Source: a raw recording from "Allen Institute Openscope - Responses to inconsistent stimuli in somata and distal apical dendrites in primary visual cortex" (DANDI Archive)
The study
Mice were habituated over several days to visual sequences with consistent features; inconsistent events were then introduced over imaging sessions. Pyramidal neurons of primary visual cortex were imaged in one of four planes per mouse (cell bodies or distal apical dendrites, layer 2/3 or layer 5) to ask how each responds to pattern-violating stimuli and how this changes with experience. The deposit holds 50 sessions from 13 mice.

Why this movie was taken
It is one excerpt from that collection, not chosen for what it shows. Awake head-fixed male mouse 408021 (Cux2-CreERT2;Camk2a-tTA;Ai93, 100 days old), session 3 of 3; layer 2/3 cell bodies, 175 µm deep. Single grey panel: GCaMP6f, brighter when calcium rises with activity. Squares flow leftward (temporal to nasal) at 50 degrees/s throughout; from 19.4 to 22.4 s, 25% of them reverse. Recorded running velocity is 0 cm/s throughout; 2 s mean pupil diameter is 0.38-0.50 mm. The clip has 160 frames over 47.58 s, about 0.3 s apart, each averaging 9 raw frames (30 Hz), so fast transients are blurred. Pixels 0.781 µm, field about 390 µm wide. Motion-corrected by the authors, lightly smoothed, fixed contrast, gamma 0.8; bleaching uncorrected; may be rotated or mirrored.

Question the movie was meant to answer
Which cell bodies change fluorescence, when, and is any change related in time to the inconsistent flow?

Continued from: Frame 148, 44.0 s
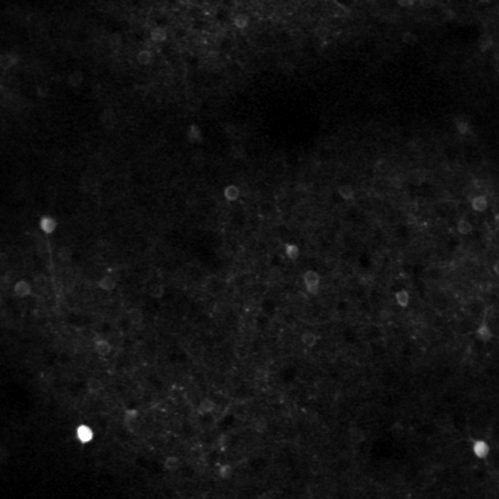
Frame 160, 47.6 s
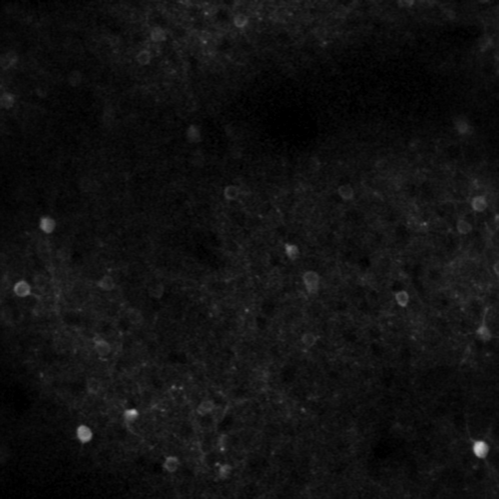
The lower-left neuron and its neighbour trade places again: the first leaves saturation by 44.6 s and decays with dark dendrites, while the neighbour brightens then and bursts most clearly by 45.8 s. Processes light on three sides of its soma, one running past the quiet lower-left cell, and fade by 46.4 s. With the lower-left cell's own arbor dark, this is the best evidence that these branches, including the one beyond, are the neighbour's. It fires again, more weakly, at 46.7-47.0 s.

The punctum beside the left-side neuron's dendrite flares at 44.9 s, as brightly as at any time, while that soma stays near baseline, again pointing to a separate source. The left-edge ring cell flares with short processes at 45.2 s, dims, then rises modestly at 47.6 s; the diagonal process lights with it while the dim soma does not. The ring-shaped cell above the centre falls by 44.6 s, so its rise was brief.

Over the whole clip, the most active cells burst before and after the reversal. A few quieter cells rose within it, the earliest 0.4 s after onset, but firing overall was no more frequent than in other stretches. One trial cannot exclude weak or sparse mismatch signals.

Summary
Layer 2/3 pyramidal neurons combine visual, recurrent and top-down input, and their spikes admit calcium that GCaMP6f reports. In this still mouse, firing was sparse and staggered. The lower-left neuron burst repeatedly before the reversal (for example 4.8, 14.4 and 15.6 s), during it (20.6 s) and after it (29.0, 36.2 and 42.5 s). Its neighbour often fired at other times (1.8, 13.2, 23.0 and 45.8 s). The left-side neuron fired mainly at 9.0 and 13.8-15.6 s, with smaller bursts at 31.4 and 43.7 s, and the central neuron at 13.8 and 41.3 s. The left-edge ring cell fired near 3-4 s, at 14.1 s, from 19.2 s just before the reversal, and often from 23.6 s onward. The bright lower-right cell fired only at 34.1-34.4 s.

In strong bursts, dendrites lit with the soma out to about 140 µm, probably because back-propagating spikes opened calcium channels. They usually dimmed within 0.3-0.6 s while the soma stayed bright, probably because thin branches clear calcium faster. Most visible somata changed little.

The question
Partly answered. The movie shows clearly which cells change and when. It does not establish a response to inconsistent flow. The best candidates are the lower of two touching central somata (rising at 19.8 s, 0.4 s after onset) and a ring-shaped soma right of centre (20.6-20.9 s); the first also fired at 32.0-32.6 and 33.8 s, and the second showed only this one event. The lower-left neuron also burst in the reversal, but did so similarly at 14.4 and 36.2 s, and the left-edge ring cell's burst began before onset. No population-wide change appeared at 19.4 or 22.4 s, and new events were no more frequent than in other 3 s stretches. In a clip of this mouse's previous session, showing the same field, the two candidates and the lower-left neuron gave no clear burst at the reversal. One reversal, averaged frames and saturated somata could hide weak or brief responses. In other recordings, responses to halted visual flow were smaller in stationary than in running mice (PMC8655498), so stillness may also matter.

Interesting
1. A punctum 35 µm from the left-side neuron lit at 9.6, 16.2, 18.3, 28.1 and 44.9 s without a matching somatic flare, and stayed dark in the samples when bursts lit the adjacent dendrite (15.6, 31.4 and 43.7 s). That leans toward a passing bouton or another cell's process rather than a spine on this dendrite, though a spine with weak spike-evoked calcium is possible. Sparse labelling, high-resolution imaging and glutamate imaging could tell.

2. The left-edge ring cell fired in a few separate bouts before the reversal but in more than ten events, several of them stronger, after 23.6 s. This could reflect a lasting effect of the reversal, a brain-state change or chance clustering. Mean pupil diameter was about 0.45 mm in the first 18 s and 0.39 mm after 26 s, so a drift to lower arousal is a real alternative. Repeated reversals and matched no-reversal periods would test it.

3. The most active lower-left neuron stays bright, and its nucleus fills after its cytoplasm (14.1-14.4 s). Its signal and the left-side neuron's decay over about 1.4-2.3 s, against 0.5-0.7 s in the central neuron and left-edge ring cell. This may mean indicator in the nucleus with slowly following nuclear calcium, continued spiking, or heavy expression altering the cell; nucleus-filled neurons show abnormal calcium activity in other work (PMC9699699). Nuclear filling is fairly certain, altered physiology speculative. Targeted patch recording and a nuclear-excluded indicator would test both.

